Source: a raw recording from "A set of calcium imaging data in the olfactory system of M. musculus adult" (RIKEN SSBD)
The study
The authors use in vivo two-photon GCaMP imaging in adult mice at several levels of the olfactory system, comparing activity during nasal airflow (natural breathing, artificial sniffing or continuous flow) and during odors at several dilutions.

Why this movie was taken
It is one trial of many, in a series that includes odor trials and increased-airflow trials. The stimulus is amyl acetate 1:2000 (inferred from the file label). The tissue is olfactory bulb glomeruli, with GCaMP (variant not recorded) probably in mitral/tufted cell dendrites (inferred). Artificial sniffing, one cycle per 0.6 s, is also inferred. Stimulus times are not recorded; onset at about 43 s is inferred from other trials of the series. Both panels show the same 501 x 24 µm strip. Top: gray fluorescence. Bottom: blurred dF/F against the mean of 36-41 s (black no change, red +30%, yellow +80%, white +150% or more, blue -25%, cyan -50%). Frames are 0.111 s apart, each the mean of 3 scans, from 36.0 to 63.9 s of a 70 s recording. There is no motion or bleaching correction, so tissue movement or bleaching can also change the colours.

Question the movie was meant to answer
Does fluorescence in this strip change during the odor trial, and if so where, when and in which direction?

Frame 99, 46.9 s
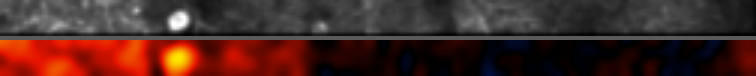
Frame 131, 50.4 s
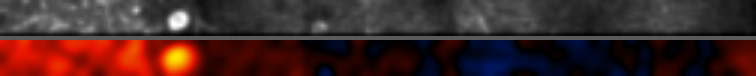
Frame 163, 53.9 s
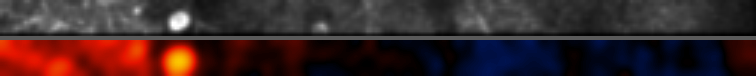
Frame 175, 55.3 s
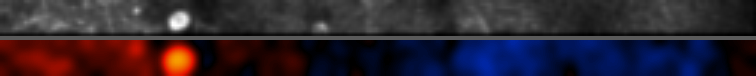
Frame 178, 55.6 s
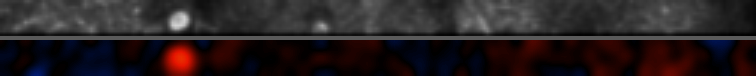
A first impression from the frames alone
The tonic part of the odor response fades while the sniff-by-sniff pulses stay nearly constant. My notes proposed that each sensory burst shrinks, but their own values argue against that as the main cause. Crest-to-trough size is about 23-26% near 44.7-46.5 s and still about 18-20% at 54-55 s, while the troughs fall from about 55% to 16%. If equal-kinetics calcium transients summed linearly, smaller bursts would shrink pulses and pedestal together. Here a tonic component is lost and the phasic drive is largely spared. Possible causes are loss of slow dendritic depolarization or of tonic glutamate between sniffs, faster calcium clearance, a falling resting level, or tonic feedback inhibition. GCaMP nonlinearity could compress the early pulses and mimic this. The split is seen in the measurements; the mechanism is inferred.

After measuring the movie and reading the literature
Sniff pulses persist while odor plateau fades
In one glomerulus, during one 11-second odor trial in a mouse olfactory bulb, the steady glow fell by more than half while the flicker with each sniff shrank by only about a fifth, but a sinking resting level could create much of that mismatch without any separate "tonic" signal being lost.

The tests that would decide the mechanism could not be run: no repeat of this odor trial, no blank to track the resting level, no stimulus trace and no unaveraged scans were available. What follows is one glomerulus in one odor trial.

Each sniff carries odor to the nose, so a glomerulus shows a calcium pulse per sniff on a raised plateau. The first reader saw the plateau fade while pulses held. That is seen. Between about 45 and 54 s the sniff-averaged dF/F falls from 0.61 to 0.28 and troughs from 0.46 to 0.17, while crest-to-trough size falls only from 0.28 to 0.22, at fixed phase. In 18 of 18 cycles from the third sniff on, the rise stays within 0.18-0.26 as troughs fall steadily; the rises do decline slightly. The first two rises are larger, 0.60 and 0.37. Against the pre-odor zero, pulses are kept 1.5-1.7 times better than the mean, in 110 of 110 small blocks. Clipping, repeated frames, movement and 3-scan averaging do not make this.

The step to "a tonic drive is lost" is weaker. When the stimulus ends the glomerulus settles 12-13% below its starting level. A linear ramp of zero to that floor cuts the disproportion to 1.1-1.2, and to 0.9-1.0 in the airflow trial. Synthetic proportional responses on such a sinking floor look strongly disproportionate, 1.84, when measured from the original zero. But the ramp is assumed: if the floor drops at once, 1.3-1.4 remains in both trials, and the floor required for full proportionality in the earliest window is deeper than the one measured. So the sinking floor explains much, not demonstrably all.

Other doubts remain. Early between-sniff drive is present with calcium clearance of 0.35 s and absent at 0.5 s. A saturating indicator fits the odor trial alone; the shared fit is poor, but the airflow trial fits poorly by itself. The slow part also follows the nearly pulse-free region beside it (r=0.988). In the airflow trial every region ends below its start, so some bleaching or focus change is possible.

My reading, inferred at about 60%, is adaptation on a sinking floor. A true two-drive split is about 20%.

The source paper was not available. The nearest paper opened, PMC8059884, already reports adapting inhalation-by-inhalation responses and a tonic glutamate component; what is left is only the separate measurement of pulse and pedestal during adaptation, in one trial.

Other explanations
1. A genuine tonic component lost while phasic drive is largely kept (about 20%). For: the residuals above; with tau 0.35 s, near the odor-trial offset tau of 0.37 s (0.35-0.43 by start frame), mean drive halves (1.61 to 0.82), modulation falls 22% (2.44 to 1.89) and trough drive goes 0.47 to about 0. Against: at tau 0.5 or 0.7 s early trough drive is already zero or negative, and the airflow-trial offset tau is 0.69±0.14 s; these floors are relative to the pre-odor zero.
2. GCaMP compression of early pulses (about 15%). For: a saturating curve fits the odor trial alone (chi2 1.8-4.3, 4 dof; ceiling 0.475-0.55 vs observed ROI maximum 0.43 gray units). Against: one curve for both trials fits poorly with pre-odor base (chi2 94-96, 9 dof), less badly with post-odor base (21, 9 dof), but the airflow trial alone already fits poorly (11-20, 4 dof), so the joint failure is weak evidence. Pixel quartiles at early dF/F 0.53 to 1.04 keep the same mean fraction (0.52-0.53), with amplitude ratios 0.77-0.83; inert background could level this. Not excluded.
3. Bleaching, movement or focus as main cause (unlikely). Shifts no more than about 0.12 raw px; end/pre levels are 0.94-0.97 at right against 0.84 in this ROI; the soma keeps its plateau (0.83 to 0.71). Against this dismissal: in the airflow trial all seven regions end at 0.76-0.92, and region M1 drifts -1.5%/s before the odor, so part of the sinking floor could be bleaching or focus.
4. A shared or out-of-focus slow signal: L slow component follows the nearly pulse-free neighbour M1 (r=0.988, slope 1.73), but its loss is larger and follows L's pulse map (pixel r=0.70). Partial share possible.
5. Falling odor concentration, 6. faster calcium clearance over time: untested. Neither can be run without stimulus traces or several offsets.

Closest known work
Nearest: PMC8059884 (opened, passages read): glutamate imaging on mitral/tufted dendrites, including 2-Hz inhalation in anesthetized mice. Same: pulses on successive inhalations with adapting, facilitating or sustained patterns; it names a tonic component that can increase with concentration; glutamate and calcium adaptation indices agree (r=0.87 anesthetized). Differs, and all that is left as new here: in the passages read it does not measure pulse amplitude and pedestal separately during adaptation.
PMC3610170 (opened, passages read): time courses predicted by summing sniff responses; in awake mice a decay by sniff number improved it. Differs: wide-field, pulses scale, no split seen.
PMC6597857 (opened, passages read): artificial inhalation, GCaMP6f; prolonged excitation may shape tonic excitability across inhalations. Differs: 0.25-Hz inhalations chosen to minimise adaptation.
PMC5719977 (opened, passages read): mitral somata adapt to continuous odor; no sniff-resolved split seen.
PMC4672005 (opened, passages read): spikes over the first seven sniffs; temporal profile changes while total count does not reliably change. Differs: awake, spikes.
PMC4585128 (opened, passages read): habituation attributed to the periphery; tests pulses after a 30-s odor.
PMC7378796 (opened, passages read): sniff-locking in mitral/tufted cells; no such split seen.

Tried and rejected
Rejected as main cause: display clipping and repeated frames, lateral movement, pulse phase drift, and frame averaging: synthetic proportional responses passed through 3-scan averaging return 0.99. Uniform bleaching is unlikely in the odor trial but not removed. Not rejected: sinking resting level, indicator saturation, shared out-of-focus signal. Deconvolution cannot settle the between-sniff floor because it changes with the assumed tau. Soma gray is 17% clipped, so soma values come from colour. Could not be run: odor repeats, dilutions, blanks, unaveraged scans, glutamate or axon-terminal imaging.

